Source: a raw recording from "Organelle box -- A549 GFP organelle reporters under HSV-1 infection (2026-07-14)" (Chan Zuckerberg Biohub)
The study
Live human A549 lung adenocarcinoma cells, each well carrying one GFP-tagged organelle marker, were left uninfected or given mCherry-tagged herpes simplex virus 1 (HSV-1) at MOI 3, and imaged by spinning-disk confocal.

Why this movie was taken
It is one of 32 infected fields (wells C3, D3) filmed with this marker, alongside 18 uninfected fields (A3, B3). It was not chosen for what it shows and may be uneventful. Four panels show one field. Top left: GFP, labelled ATG101 (autophagosome formation sites), but the name is doubtful: the pattern matches EDC4 (P-bodies) on its other plates, so two lines may have been swapped. Top right: label-free phase, one plane. Bottom left: viral mCherry, which fills infected cells, one plane. Bottom right: Hoechst (DNA), one plane. Six frames, at 0, 3, 6, 9, 12 and 15 h after virus was added; 0.351 µm per pixel. GFP is a maximum projection that may not span the cells' whole depth. Fluorescence has gamma 0.7 and fixed contrast; the brightest parts can saturate. Bleaching, drift and focus are uncorrected. Cells can move, divide or detach unseen between frames.

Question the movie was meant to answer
Do the GFP pattern, cell shape, nuclei and viral mCherry signal change over 15 h after virus addition, and if so, when and in which cells?

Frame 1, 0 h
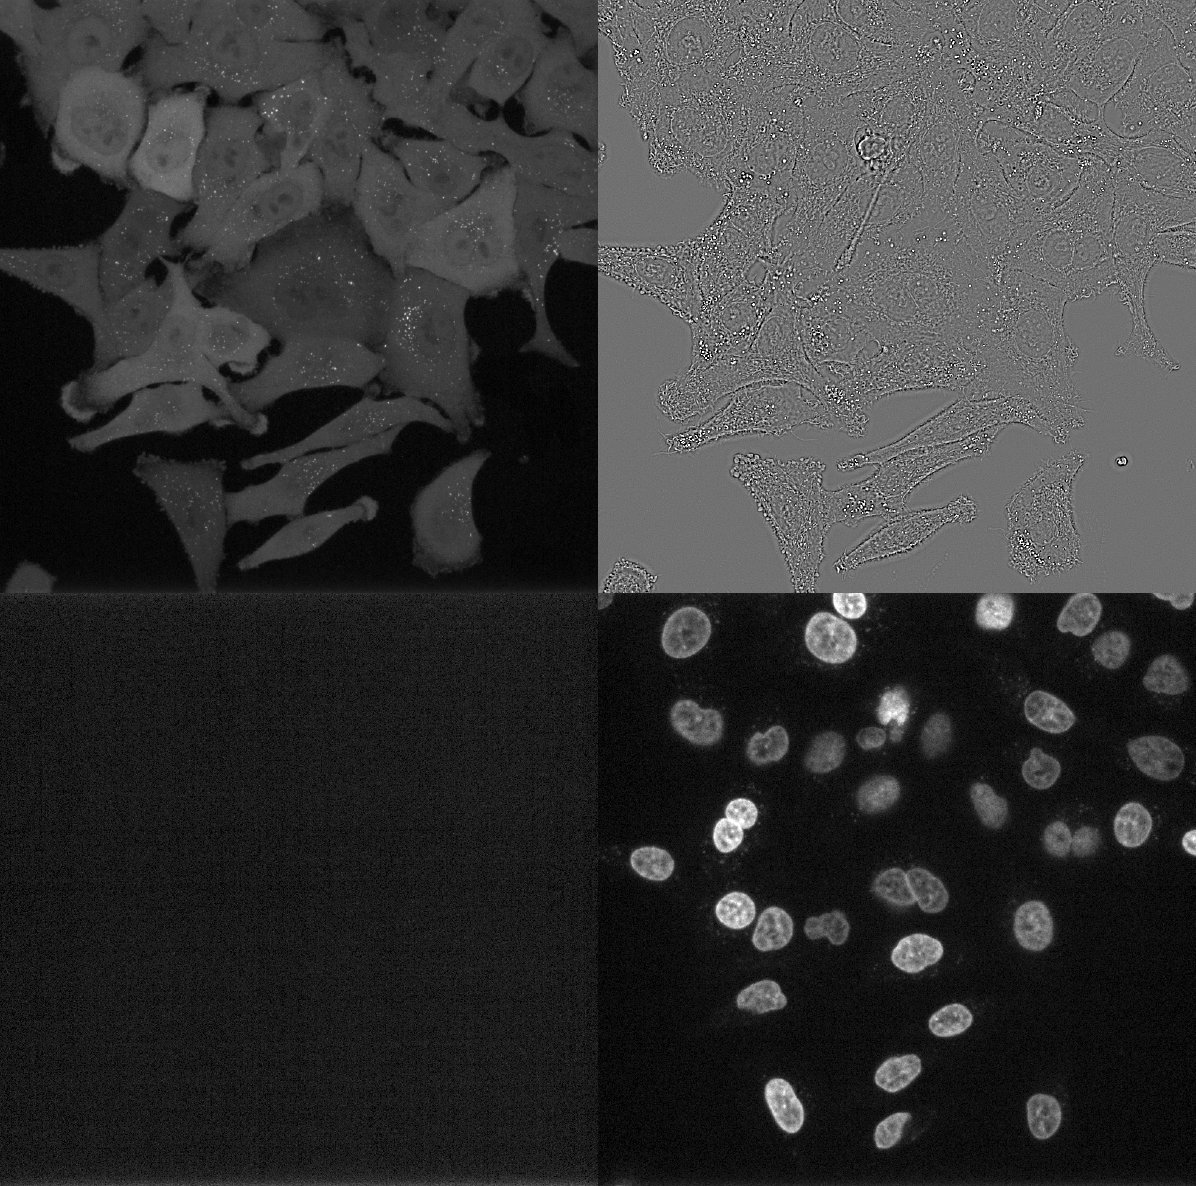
These A549 cells, a lung epithelial line, are at the starting point, before any visible viral gene expression: the mCherry panel holds only camera noise. Incoming HSV-1 must fuse with the cell, travel to the nucleus and release its DNA there, where immediate-early, early and late genes are expressed in turn, so reporter protein needs time to build up. At MOI 3, about 95% of cells would be expected to receive virus if infectious particles land randomly.

The cells are well spread, covering about two thirds of the field as a sheet with a ragged free edge where elongated cells extend protrusions. Most nuclei are smooth ovals with textured chromatin and dark nucleoli; a few are lobed, and the large dim cell mid-field seems binucleate. One small, rounded, refractile body over a small oval nucleus is probably a cell already failing, too early to blame on the virus. The brighter, irregular nucleus beside it cannot be called damaged from one optical plane.

The GFP-tagged protein is mostly diffuse in cytoplasm, with small puncta ranging from few to dozens per cell. If it is EDC4, an mRNA-decapping scaffold, these are P-bodies, which could respond to viral mRNA destruction by the vhs protein. If it is ATG101, they mark autophagosome initiation, a pathway HSV-1 ICP34.5 restrains through Beclin 1 (PMC9655901). Puncta alone cannot decide between them.

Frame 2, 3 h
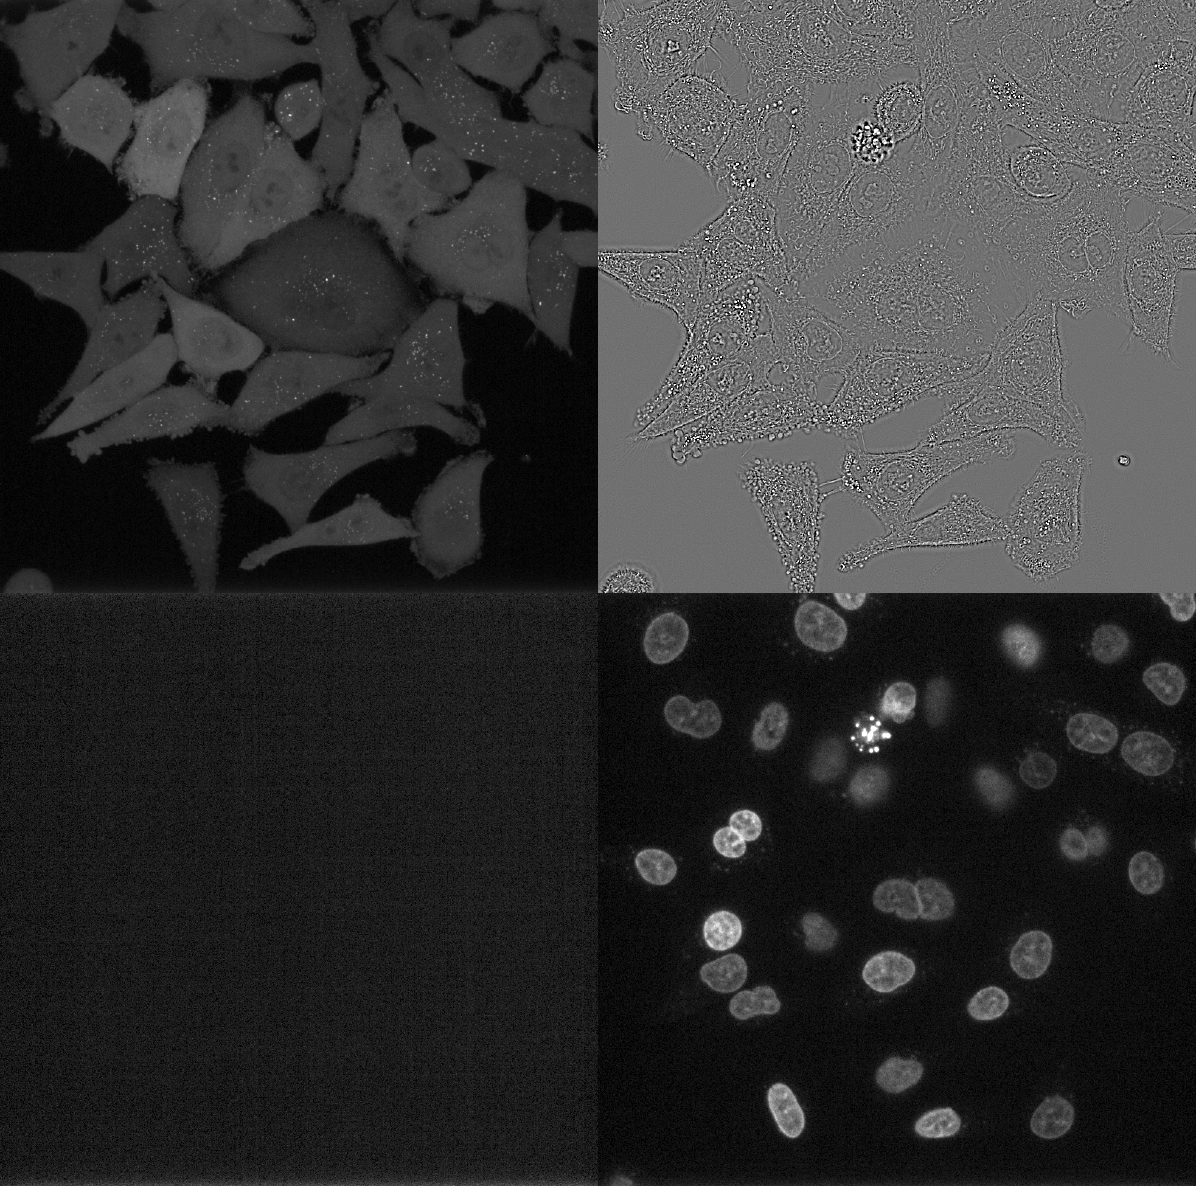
Any infection is still in its silent phase: no cell shows mCherry above noise at 3 h. Immediate-early genes are often already active by this time in other HSV-1 infections, so this shows only that too little reporter has accumulated to detect.

One cell has died, most likely by apoptosis: its DNA has condensed into many compact, intensely stained balls inside a blebbed body. It lies where the rounded body was at 0 h, so that cell was probably failing before the virus could act. The irregular nucleus beside it is now smoother and sits in a small, rounded, GFP-positive cell that looks alive.

The other cells remain motile: those at the free edge have shifted and reshaped, gaps have opened around the large binucleate cell, and a cell farther right has rounded. Most nuclei keep textured chromatin, without clear virus-like margination. GFP puncta persist unevenly, with no consistent change across the sheet.

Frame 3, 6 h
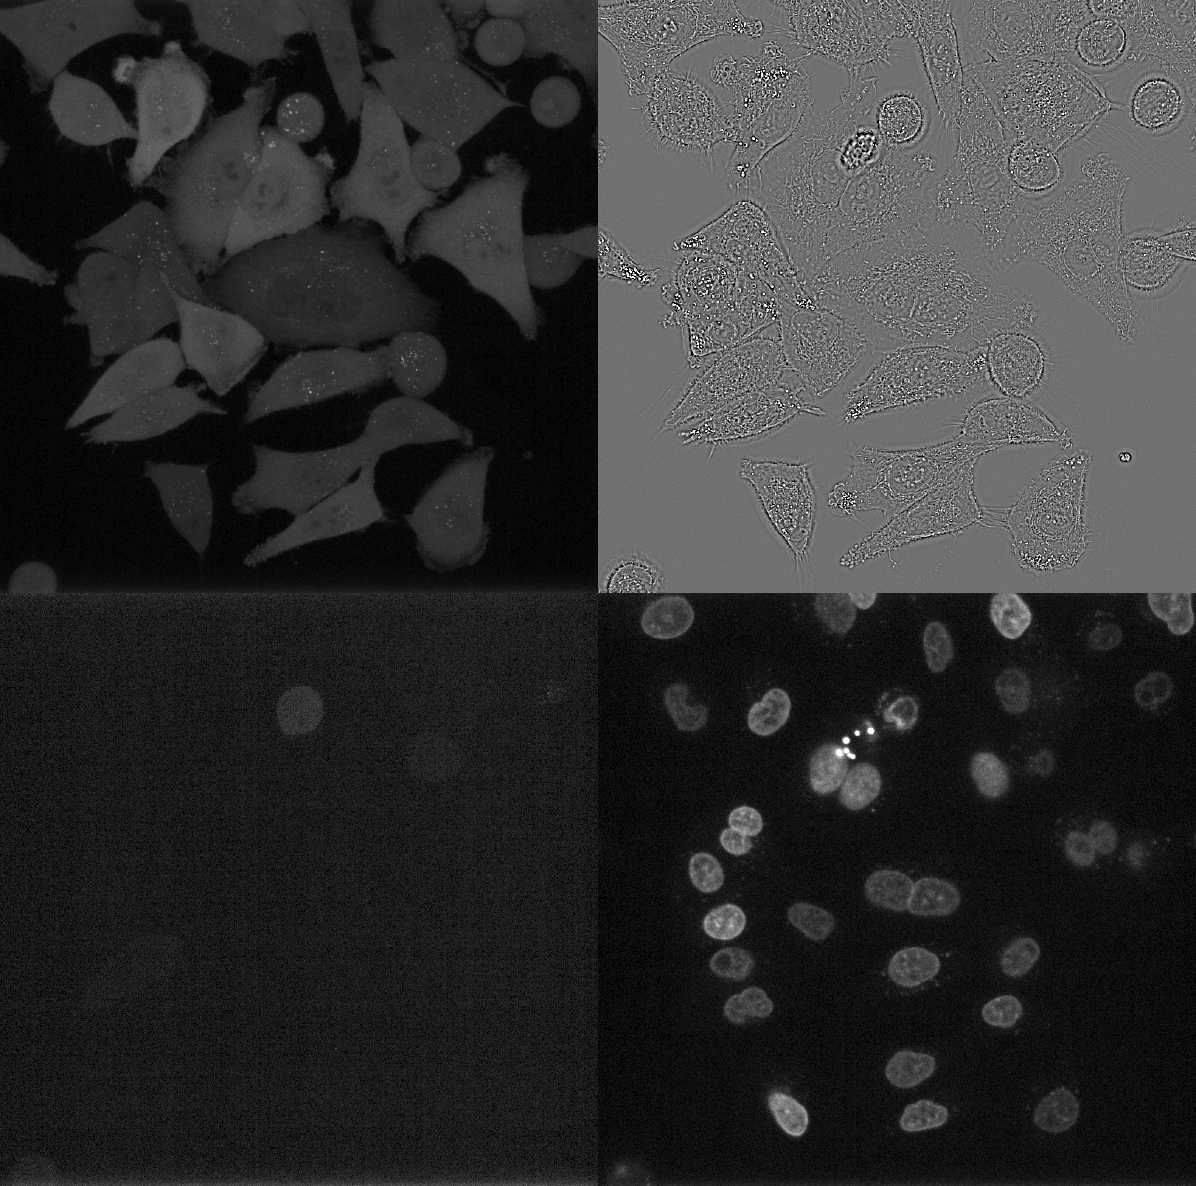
HSV-1 gene expression has become detectable in a minority of cells, at least four. The small rounded cell beside the apoptotic body has the clearest mCherry, and its Hoechst signal has redrawn into an irregular rim around a dim interior. Such margination is known in HSV-1 infection, where growing replication compartments displace host chromatin (PMC5378911). A flatter, elongated cell at the lower-left free edge has faint mCherry and a similarly hollow nucleus, so nuclear remodelling can precede rounding. A newly rounded cell at the upper right is also barely positive. Brightly GFP-positive neighbours lack mCherry, arguing against bleed-through.

More cells have rounded or retracted, notably at the upper right, and the sheet's cover has dropped from about two thirds of the field to just over half; several nuclei there are dim or hollow. None shows condensed chromosomes, so mitosis is unlikely. Uninfected cells spread over the same hours, so early viral cytopathic effect is the better explanation, although most rounded cells have little or no detectable mCherry. The apoptotic body has broken into fewer, scattered DNA fragments.

GFP puncta look sparser in the upper-right cells and the large binucleate cell but remain bright in one newly rounded cell. Puncta also thin out early in uninfected fields, so this need not be a virus effect.

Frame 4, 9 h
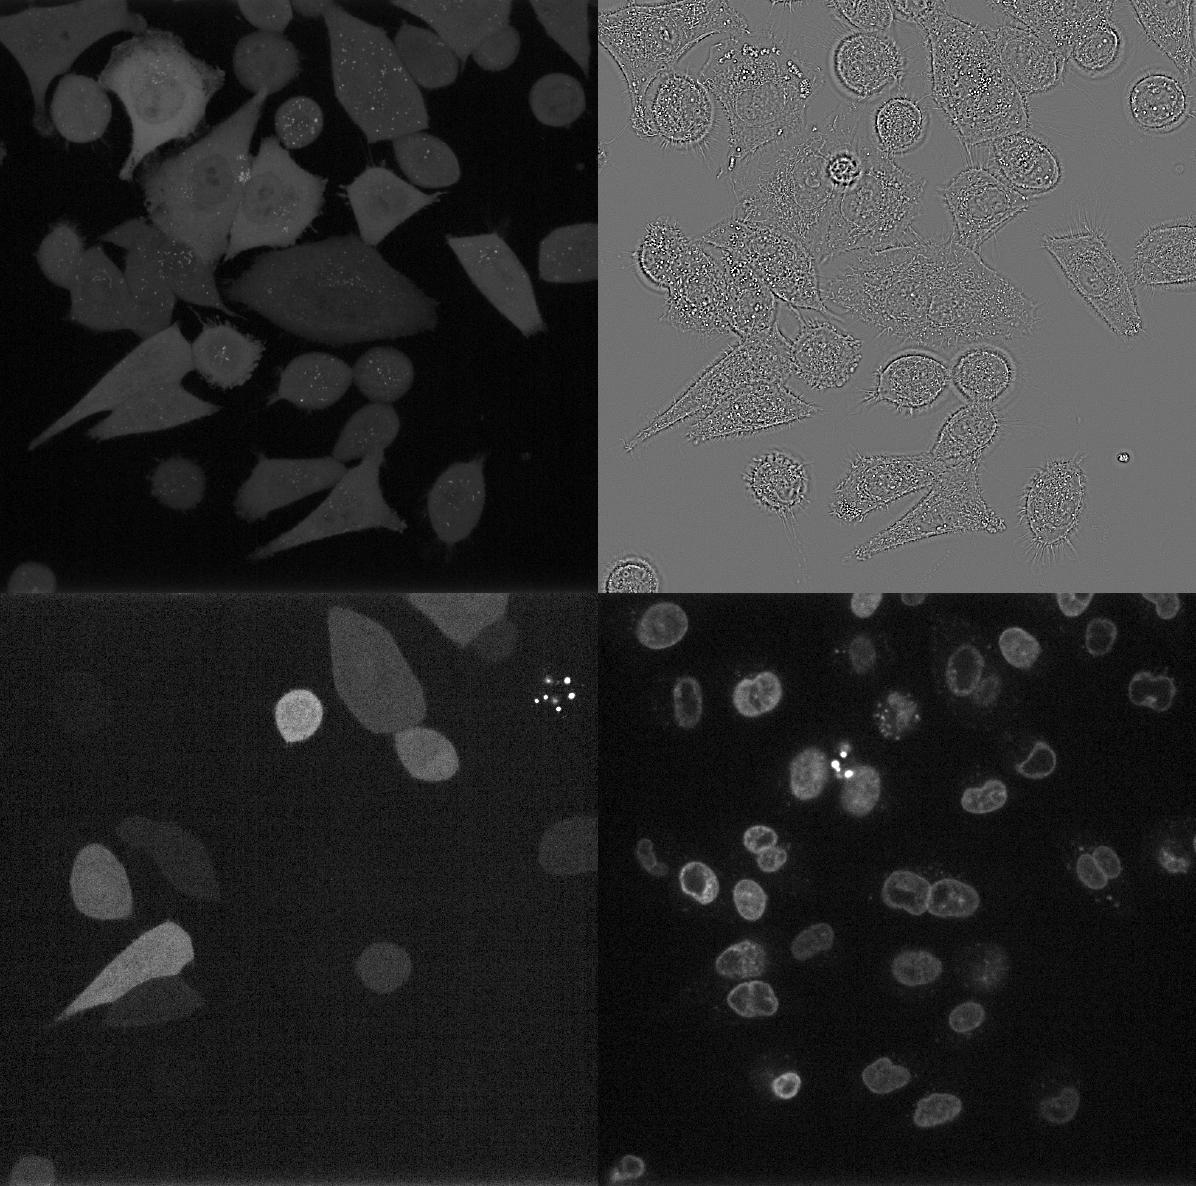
HSV-1 expression has spread from a few cells to about a dozen, at very different levels, as expected if genome delivery and the start of transcription vary between cells. The rounded upper-right cell that was barely positive at 6 h is now clearly mCherry-positive with a sharp chromatin rim, supporting viral infection behind its rounding. Another rounded cell there concentrates mCherry in intense dots, perhaps aggregates or vesicles.

Nuclear margination is more widespread, probably reflecting replication compartments pushing host DNA outward. It also appears in some cells with little or no mCherry, including one nucleus of the still-spread binucleate cell. The first bright cell has gone further, its DNA now coarse and speckled.

More cells have retracted, leaving thin fibres, yet one of the brightest remains elongated and several rounded cells lack mCherry, so rounding does not simply track reporter level.

GFP puncta persist in several strongly positive cells, arguing against their wholesale loss upon infection.

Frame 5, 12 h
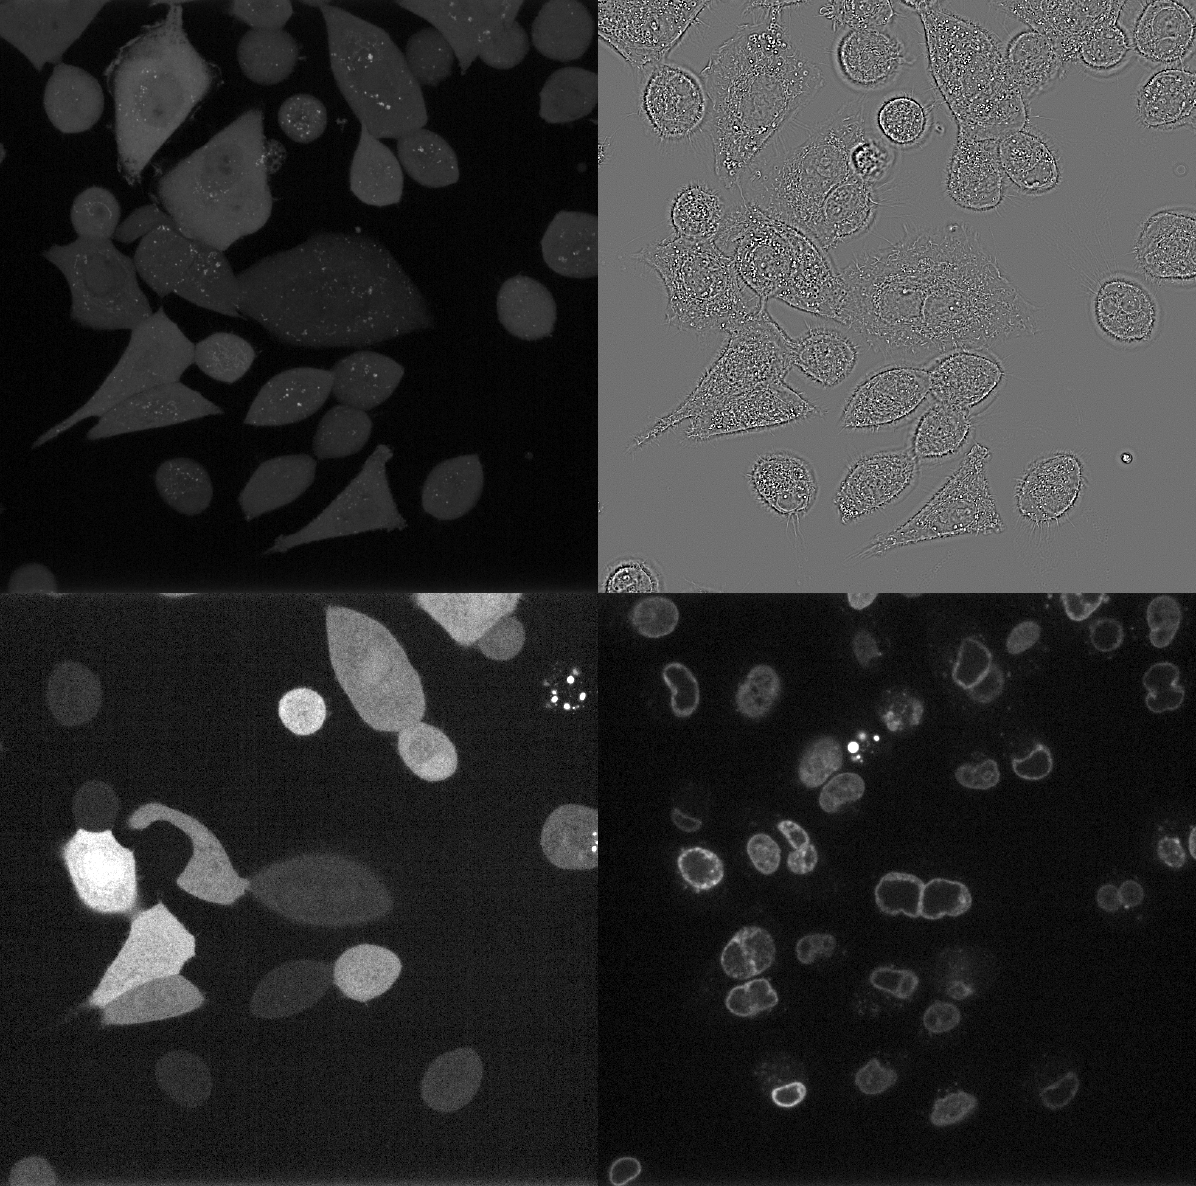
HSV-1 expression is strengthening in cells already positive and becoming detectable in more. The marginated cell at the left edge is now the brightest for mCherry. The large binucleate cell and the rounded cell at the lower right are newly positive, while the other rounded cell nearest the bottom and one at the upper left have risen from barely detectable. In the binucleate cell both nuclei now have hollow centres and sharp chromatin rims; one was already partly hollow at 9 h, before mCherry was detectable. The lower-right cell followed the same order, so margination, probably from replication compartments, can reveal infection before this reporter does.

A mCherry-negative cell with an evenly textured nucleus sits in the curve of a positive, marginated one, and two GFP-bright spread cells also remain negative. A third GFP-bright cell, spread at 9 h, has rounded up against one of them while still negative, and other negative cells have retracted too, so shape remains a poor guide to reporter level.

GFP puncta are brighter and more numerous than at 9 h in the binucleate cell, and brighter in the elongated positive upper cell. Focus or thickness could contribute, but some infected cells may be reassembling these structures after an earlier dip. The dotted mCherry cell has little diffuse signal, yet its nucleus is hollow with a chromatin rim, so it is probably infected and its reporter perhaps trapped in aggregates or vesicles.

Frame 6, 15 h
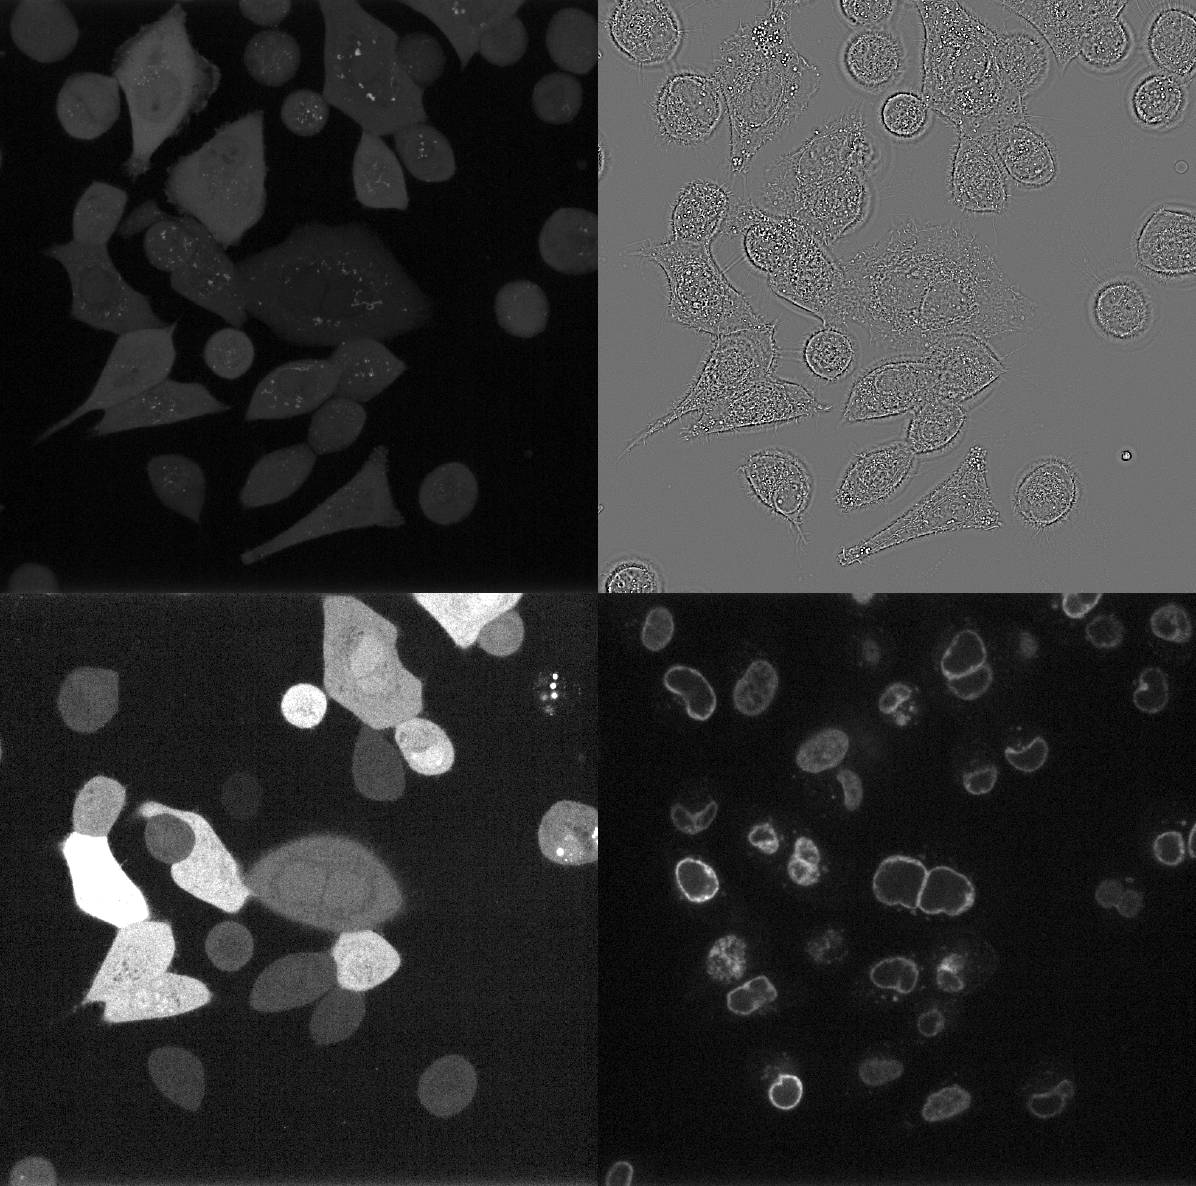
HSV-1 expression is still advancing, with about two dozen cells now mCherry-positive. The left-edge cell saturates, its upper neighbour has gone from faint to strong, and five negative cells have become visibly positive. One is the cell in the curve of its infected neighbour: its textured nucleus has become hollow and clumped as the cell rounded. Another is the third GFP-bright cell, which had rounded while negative; it is now faintly positive with a shrunken, crescent-shaped nucleus. Slow primary infection or virus from neighbours could explain these late starts.

In the binucleate cell, mCherry fills both swollen, chromatin-poor nuclei and is weaker along their rims. The upper of the two lower-left positive cells has dark mCherry specks over coarse chromatin, probably where dense DNA excludes the reporter.

The diffuse GFP protein has fallen to a little over half its 0 h level across the field, dimming in negative cells too. Uninfected fields show no such net loss by 15 h, so bleaching alone is unlikely. Viral shutoff of host protein synthesis is a plausible cause; vhs enters with the virus particle (PMC7925104). GFP puncta have become coarser and partly elongated in the binucleate cell, gathering around its nuclei, and coarser in the elongated upper cell. This suggests clustering or fusion late in infection, but does not settle the marker's identity.

Several spread cells with textured nuclei, including the two remaining GFP-bright ones, stay negative. The cells now cover little over a third of the field. The apoptotic DNA is no longer seen, though a small granular remnant persists in phase.

